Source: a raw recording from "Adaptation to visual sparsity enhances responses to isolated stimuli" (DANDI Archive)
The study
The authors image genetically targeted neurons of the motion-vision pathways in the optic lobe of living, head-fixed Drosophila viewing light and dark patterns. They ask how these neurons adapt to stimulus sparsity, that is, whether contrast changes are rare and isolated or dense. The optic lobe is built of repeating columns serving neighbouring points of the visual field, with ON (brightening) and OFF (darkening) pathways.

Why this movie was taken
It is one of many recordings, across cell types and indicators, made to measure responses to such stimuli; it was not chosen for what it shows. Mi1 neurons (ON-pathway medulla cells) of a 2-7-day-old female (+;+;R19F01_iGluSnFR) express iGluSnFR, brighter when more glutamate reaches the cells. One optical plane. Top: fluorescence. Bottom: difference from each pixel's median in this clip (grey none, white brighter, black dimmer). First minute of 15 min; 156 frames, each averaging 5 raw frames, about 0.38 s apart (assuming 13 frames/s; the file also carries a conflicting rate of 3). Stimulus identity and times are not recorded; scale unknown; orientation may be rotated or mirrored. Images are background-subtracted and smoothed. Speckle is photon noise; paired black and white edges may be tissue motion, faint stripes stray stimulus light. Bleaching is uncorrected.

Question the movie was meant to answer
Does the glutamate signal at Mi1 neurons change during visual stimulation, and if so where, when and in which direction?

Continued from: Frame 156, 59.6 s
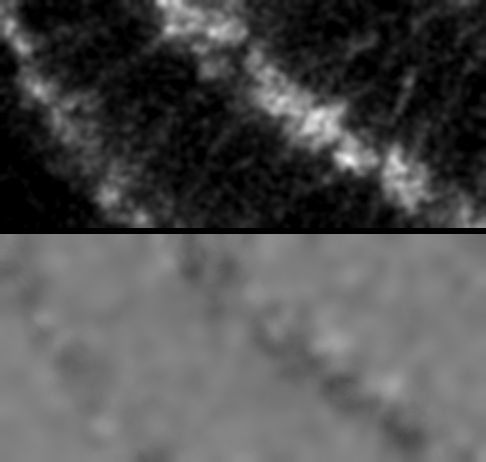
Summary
Mi1 neurons relay brightening in the ON pathway. From other work, glutamate on Mi1 in layers M1 and M5 rises at light-off and falls at light-on, following L1, and chloride channels gated by glutamate and GABA help turn this into ON responses (PMC6845231). iGluSnFR reports that input, not Mi1's own activity. The arbors here form a bright, clumped layer and a dimmer one, probably M5 with either M1 or M9-10.

From about 4 to 17 s, glutamate rose and fell across both layers about every 2 s, with dim-layer highs near 4.6, 6.9, 8.8, 10.8, 13, 15 and 16.9 s, up to 45% above and 31% below its clip median. The rhythm then stopped. Later, four brief waves passed along the columns, each in roughly 1 s: at 27.3-28.1 and 55.8-56.5 s in one direction, and at 38.5-39.6 and 46.9-47.7 s in the other. Both layers were low from about 30 to 38 s, probably mostly from displacement or a depth shift. By 59.6 s only weak, edge-like differences remained.

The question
Yes, very probably. The glutamate signal at Mi1 changes in both directions, most strongly in the dim layer, and in step but less in the bright one. It is broad across columns until 17 s and then local and travelling. Four other flies of the study show the same 2.0-2.1 s rhythm, ending at the same time, and at least two show the later waves within about a second of these and in the same order along the layer. A stimulus common to the recordings explains this; the layers' positions do not follow the rhythm.

The movie does not record the stimulus. Alternating wide-field light and dark, then moving edges or bars, are inferences, and rise-at-darkening comes from other work. Movement adds to the signal, including small tissue steps at 38.5-38.8 and 47.7 s, and bleaching may explain the bright layer's early excess.

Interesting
1. The early rhythm keeps its swing for seven cycles without steady decline, so the input shows no clear adaptation to this dense, regular change. Confidence in the rhythm and its visual origin is high, in the lack of adaptation moderate, because only seven cycles are seen. Comparing the same flashes after a long blank would test this.

2. The later rises travel along the columns and reverse direction, often with a dip just ahead. Something brightening and then darkening each point as it moves could do this. Confidence in the travel is high, in the stimulus low to moderate. Receptive-field mapping with stimulus records and unaveraged frames would give speed and polarity.

3. The dim layer swings about five times more than the bright one in proportion, and about twice as much in absolute signal, so a higher baseline in the bright layer cannot be the whole reason. This is not what is reported for M9-10, where responses are weak and occur at both light-on and light-off (PMC6845231); the dim layer may be M1, or receive another glutamate source. Confidence is high for the difference, low for its source. Imaging all Mi1 layers during known flashes, with L1 or other glutamatergic inputs silenced, would test this.

